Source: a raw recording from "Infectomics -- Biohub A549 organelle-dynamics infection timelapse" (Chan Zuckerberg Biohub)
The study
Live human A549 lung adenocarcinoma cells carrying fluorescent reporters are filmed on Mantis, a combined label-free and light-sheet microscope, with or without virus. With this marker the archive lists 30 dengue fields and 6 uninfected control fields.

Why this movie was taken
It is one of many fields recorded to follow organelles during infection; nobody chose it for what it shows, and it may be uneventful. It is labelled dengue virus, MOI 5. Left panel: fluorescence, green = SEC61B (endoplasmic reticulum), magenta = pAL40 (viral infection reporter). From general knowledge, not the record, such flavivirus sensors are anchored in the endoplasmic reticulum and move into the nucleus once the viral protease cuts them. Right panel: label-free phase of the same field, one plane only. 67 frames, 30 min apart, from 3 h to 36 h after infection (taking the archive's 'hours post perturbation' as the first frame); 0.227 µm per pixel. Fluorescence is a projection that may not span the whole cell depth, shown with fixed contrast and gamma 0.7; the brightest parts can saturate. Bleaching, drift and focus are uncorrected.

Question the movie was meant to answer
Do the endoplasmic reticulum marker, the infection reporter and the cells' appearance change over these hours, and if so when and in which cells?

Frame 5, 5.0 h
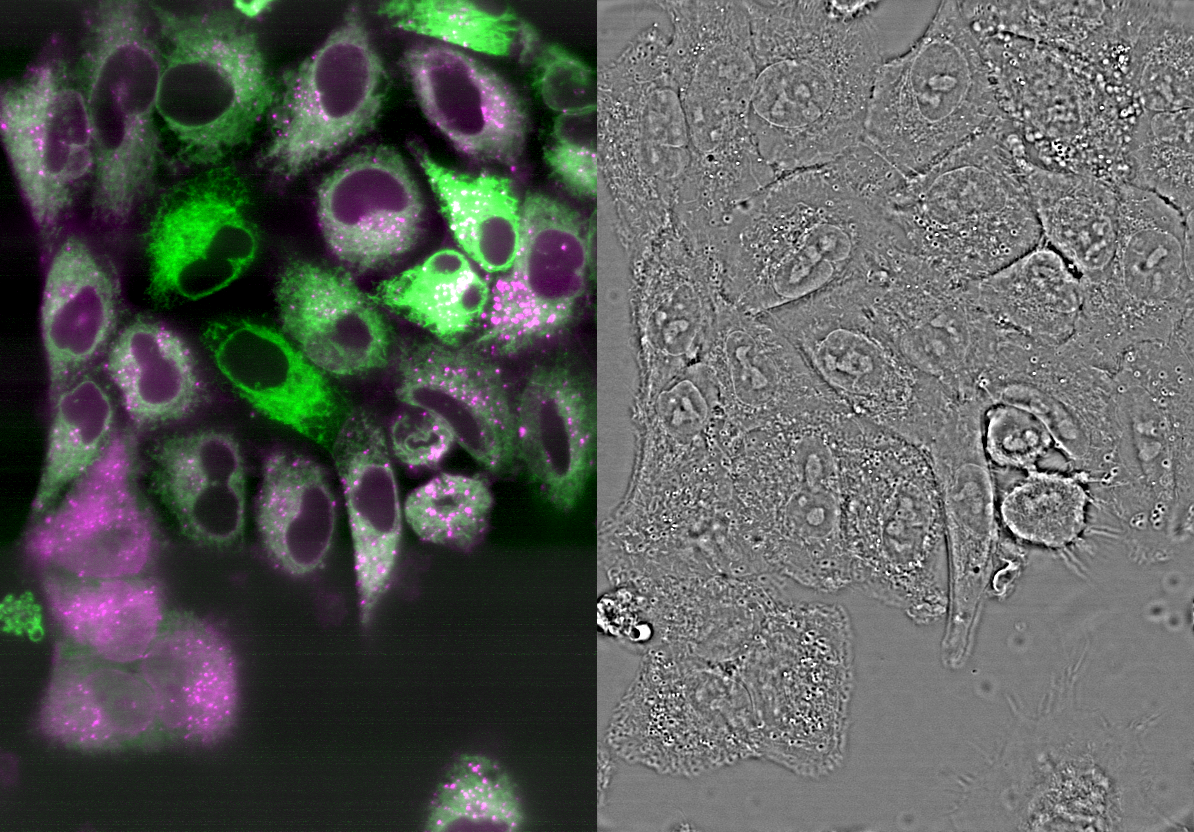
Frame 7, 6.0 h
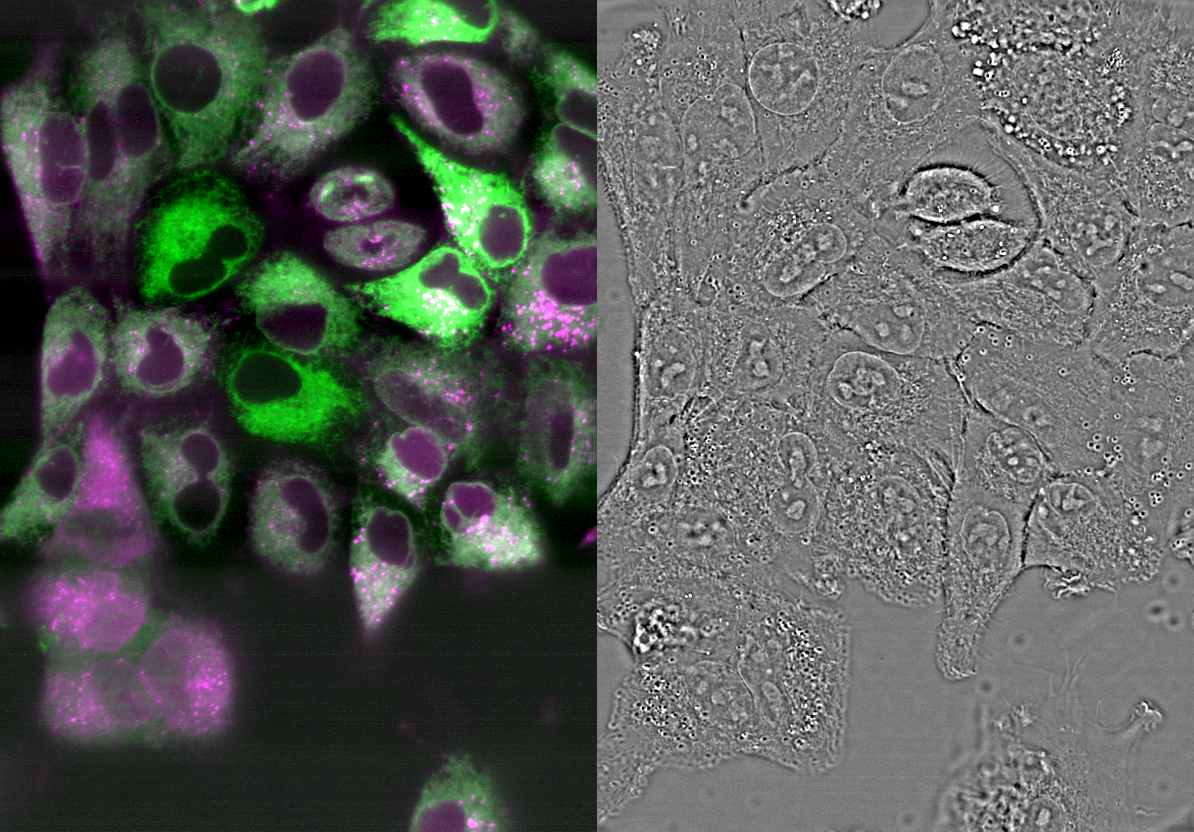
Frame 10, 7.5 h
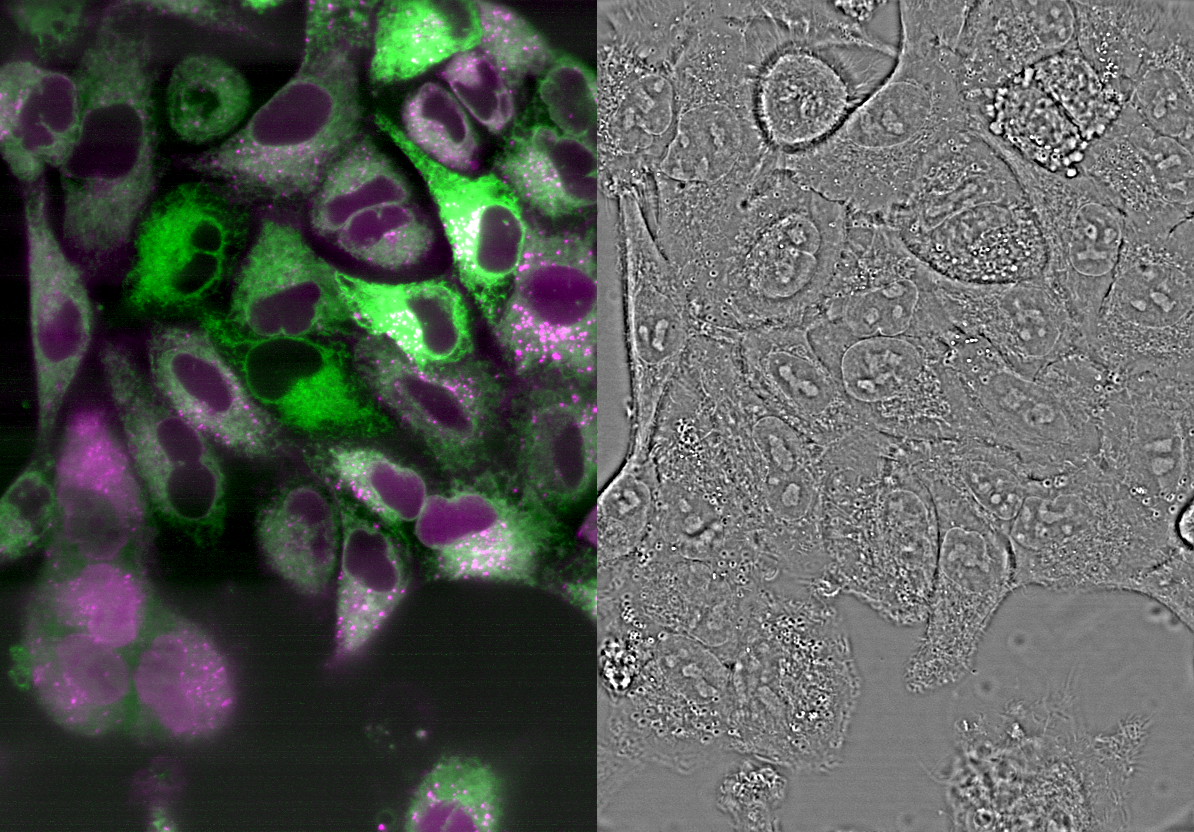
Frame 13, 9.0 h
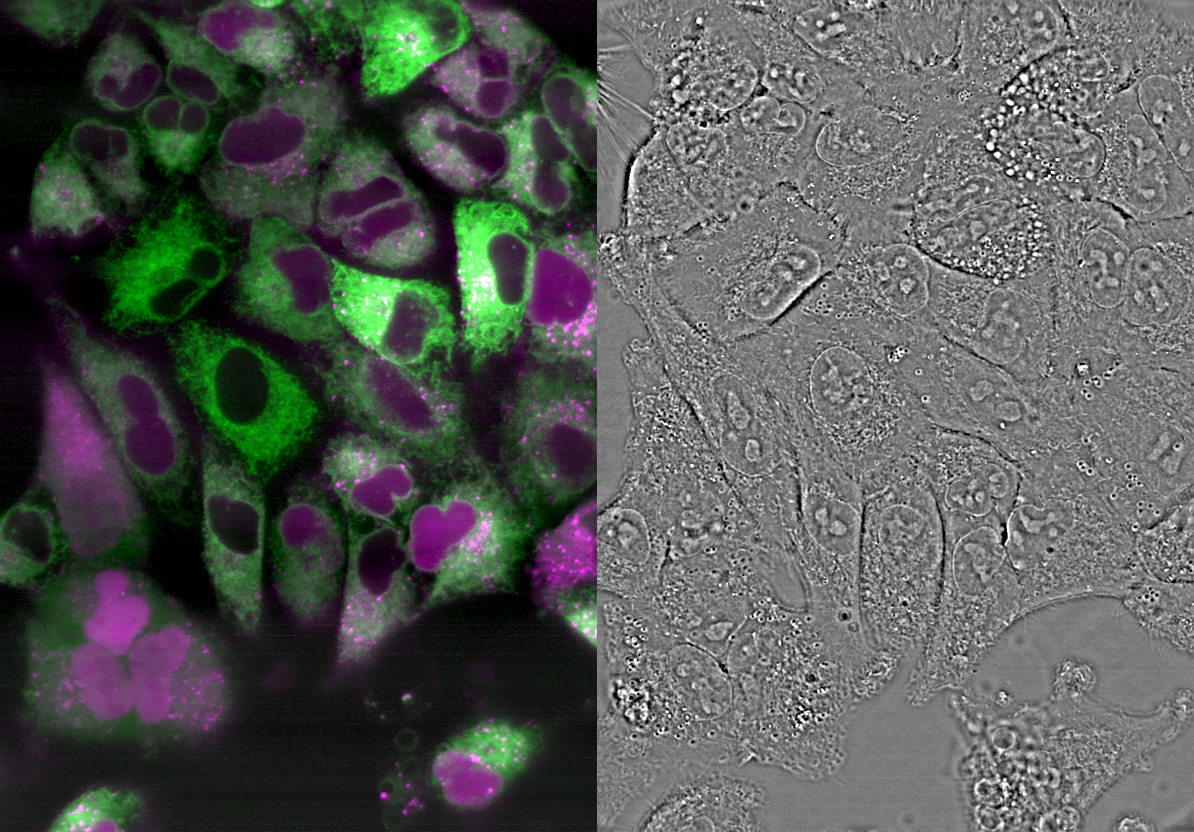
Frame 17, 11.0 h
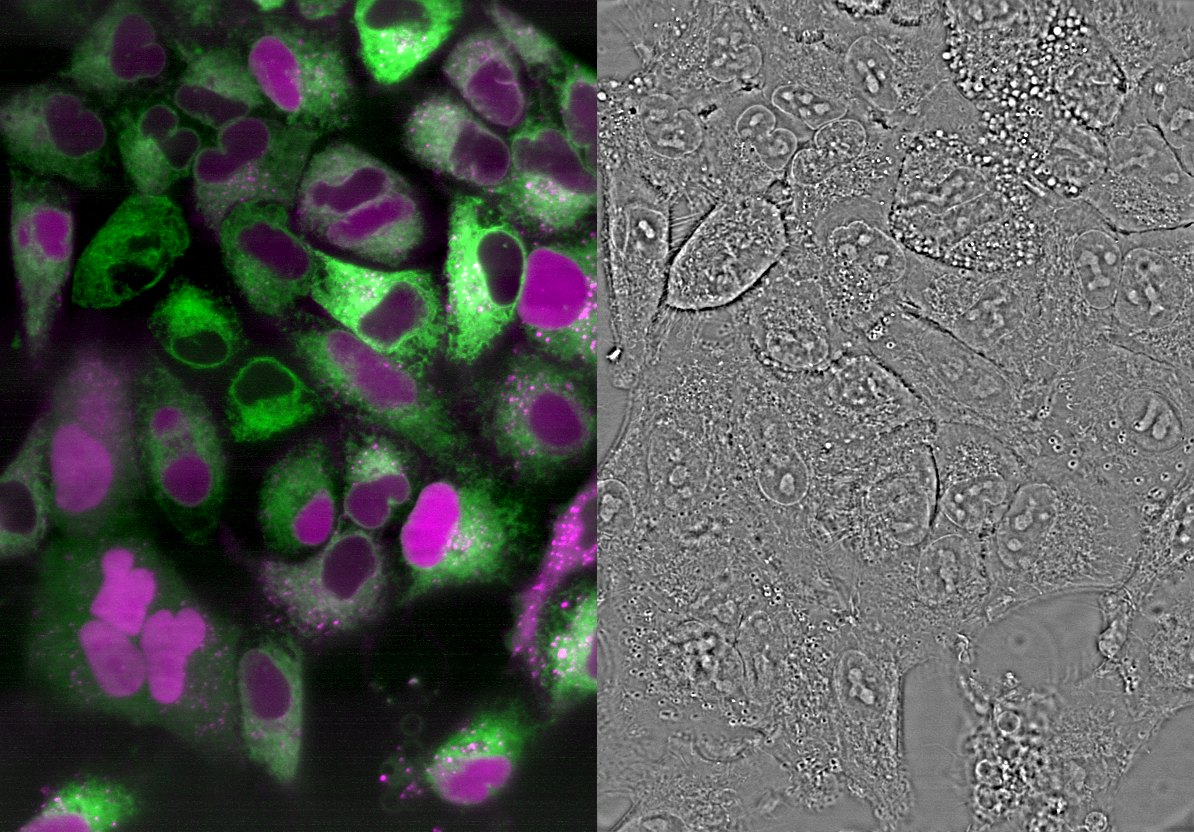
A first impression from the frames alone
Sensor release is absent through a whole cell cycle in one branch of a lineage. Frames: both sisters inherit abundant SEC61B and pAL40, yet only one loads its nucleus. The tall cell stays dark until it divides at 28.0 h, and both daughters stay dark to 36.0 h beside strongly loaded neighbours. Established: cutting by a viral protease would be cell-autonomous, and a viral population can miss cells or be blocked by innate defence. Inference: the tall branch may be uninfected, abortively infected or protected; since its sister converted, a sensor that cannot be cut is less likely though not excluded. A heritable refractory state would be the interesting case.

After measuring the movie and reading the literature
One sister cell never triggers the dengue sensor
After one cell divided about 4 hours after dengue virus was added, one daughter switched on its infection sensor within hours while the other kept the same sensor uncut for the rest of the film and divided normally; why is untested, but the simplest guess is that it was never productively infected.

The tests that would settle the cause were not available: no staining for viral RNA, NS3 or interferon response, and too few sister pairs for an agreement test. What follows is one lineage plus one supporting pair.

Seen. An A549 cell rich in ER marker and dengue sensor divided at about 4 h after infection. In one daughter pAL40 accumulated in the nucleus from 8.5-9.5 h; nucleus/ER passed 1 by 12.5 h and 6 by 19 h while its ER pool drained. In the tall daughter nuclear pAL40 only fell, 0.184 at 5 h to 0.067 at 26.5 h, with ER pAL40/SEC61B at 0.31-0.40 from 16 h. Green-only cells read 0.07-0.09, so uncut sensor remained. It divided at 28 h and both daughters stayed dark to 36 h. The observation is confirmed; projection or bleaching could hide weak cleavage but not create the contrast with the sister in the same frames.

Context. At 25.5 h, 32 of 34 marked sensor-positive nuclei in this field were loaded (31 of 33 without one doubtful point). The second exception also divided without loading, so the tall line is not unique. In D4, 15 of 16 were loaded, and the exception is one of two sisters. Elsewhere 0 of 23 loaded, though those wells are imperfect controls. Of five sister pairs followed, two were discordant.

Inferred. The simplest reading is that the tall cell was never productively infected. Six per cent escape would mean about 2.8 effective hits, against 0.7% expected at the nominal MOI of 5; the discrepancy is unexplained unless the stock was titred elsewhere. Genomes left in one sister at division, or chance infection of each, fit equally.

A state inherited from the mother is weakened, since two of three unloaded lines have a loaded sister. A state acquired later is open: the granddaughters' 8 h of darkness is no longer than the sensor's lag. Sensor failure is not excluded. The tall pair had similar sensor, but the D4 pair did not (0.504 against 0.252), and the second D3 line has an unusual pAL40/SEC61B ratio.

No paper accompanies the data. The nearest paper opened, FlavER, reports the same kind of dengue sensor and lag; Zika in A549 is similar. A phage paper describes unequal inheritance (abstract only). I found no report of sister-discordant dengue sensor loading, but some cells escaping is ordinary. Worth doing: score sister agreement across all infected fields, then stain the same cells.

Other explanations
1. Protection inherited from the mother. Against: the tall cell's sister loaded, and in D4 one daughter reached 1.15 at 15 h and 3.9 at 22.5 h while the other stayed 0.32-0.60 to 36 h. Two of three unloaded lines have a loaded sister; the third's sister is unknown. About 5%.

2. Protection arising after division (interferon-induced or cell-intrinsic) and passed on. Not excluded. The granddaughters were watched 8 h, about the sensor's lag, so heritability is not tested. About 13%.

3. Infected, but sensor not cut or product not imported. The tall pair had similar ER sensor soon after division (0.333 and 0.313 at 5.5 h) and the sister cut it. Speaking for this rival: the unloaded D4 cell began with about twice its sister's ER sensor (0.504 against 0.252 at 6 h), so the D4 sisters were not equal, and the second unloaded D3 line has an unusual pAL40/SEC61B ratio (1.28). Reporter differences cannot be dismissed. About 10%.

4. Artefact (tracking swap, bleed-through, bleaching, projection). Frames 1-6 show the division continuously; green-only cells give 0.07-0.09; neighbours load in the same frames. About 2%.

5. Mere delay. A D3 pair born at frame 5 differed by hours (nuclear 0.67 against 0.12 at 10.5 h) yet both loaded by 14.5 h. The tall line shows no rise over 31 h. Not separable from very late infection; counted within the best explanation.

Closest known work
Nearest opened: PMC9640912 (passages only). FlavER, an ER-anchored NLS reporter cut by NS2B3, dengue MOI 10 in U2OS, imaged every 20 min for 20 h; nuclear signal from about 8 h. Same sensor logic and lag. Differs: no lineages, sisters or escaping cells in the passages returned.

PMC5850402 (opened, passages): ZIKV-NLS-GFP in A549; nuclear GFP from 8-9.5 h, none in mock; scores the fraction of cells with nuclear GFP per field. Differs: Zika; no sister comparison in the passages returned.

PMC9910831 (opened, passages): transiently heritable interferon responders in mouse fibroblasts. Presumed sisters (neighbours; the authors say kinship is unproven) mostly respond with similar strength. A state present before division would predict agreement, which the discordant pairs here do not show.

PMC4697819 (not opened; abstract opening): phage P22 carrier cell, one daughter inherits the episome, the other is phage-free. Same logic; bacteria and DNA phage.

PMC10627821 (not opened): EMCV replication heterogeneity shapes antiviral response; no sister comparison in the opening.

Left as new: one filmed A549 lineage (plus one D4 pair) in which sisters differ in dengue sensor loading.

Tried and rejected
Rejected: bleed-through (green-only cells); loss of sensor (ER pAL40 stays above green-only level); tracking swap at the division (frames 1-6); uniqueness (second unloaded line in D3; one cell in D4).

Not done: a formal sister-agreement test; it needs many more pairs than these fields hold. Sister pairs followed: D3, 4 pairs, 1 discordant (the other three load in both members, one measured in a check, two by eye). D4, 1 resolved pair, discordant; a second D4 pair was not followed with certainty. Two further upper-left D3 pairs appear to load, but pairing and late fates were not secured. Total 2 discordant of 5 resolved.

Not possible from film: NS3, viral RNA or interferon-response staining.

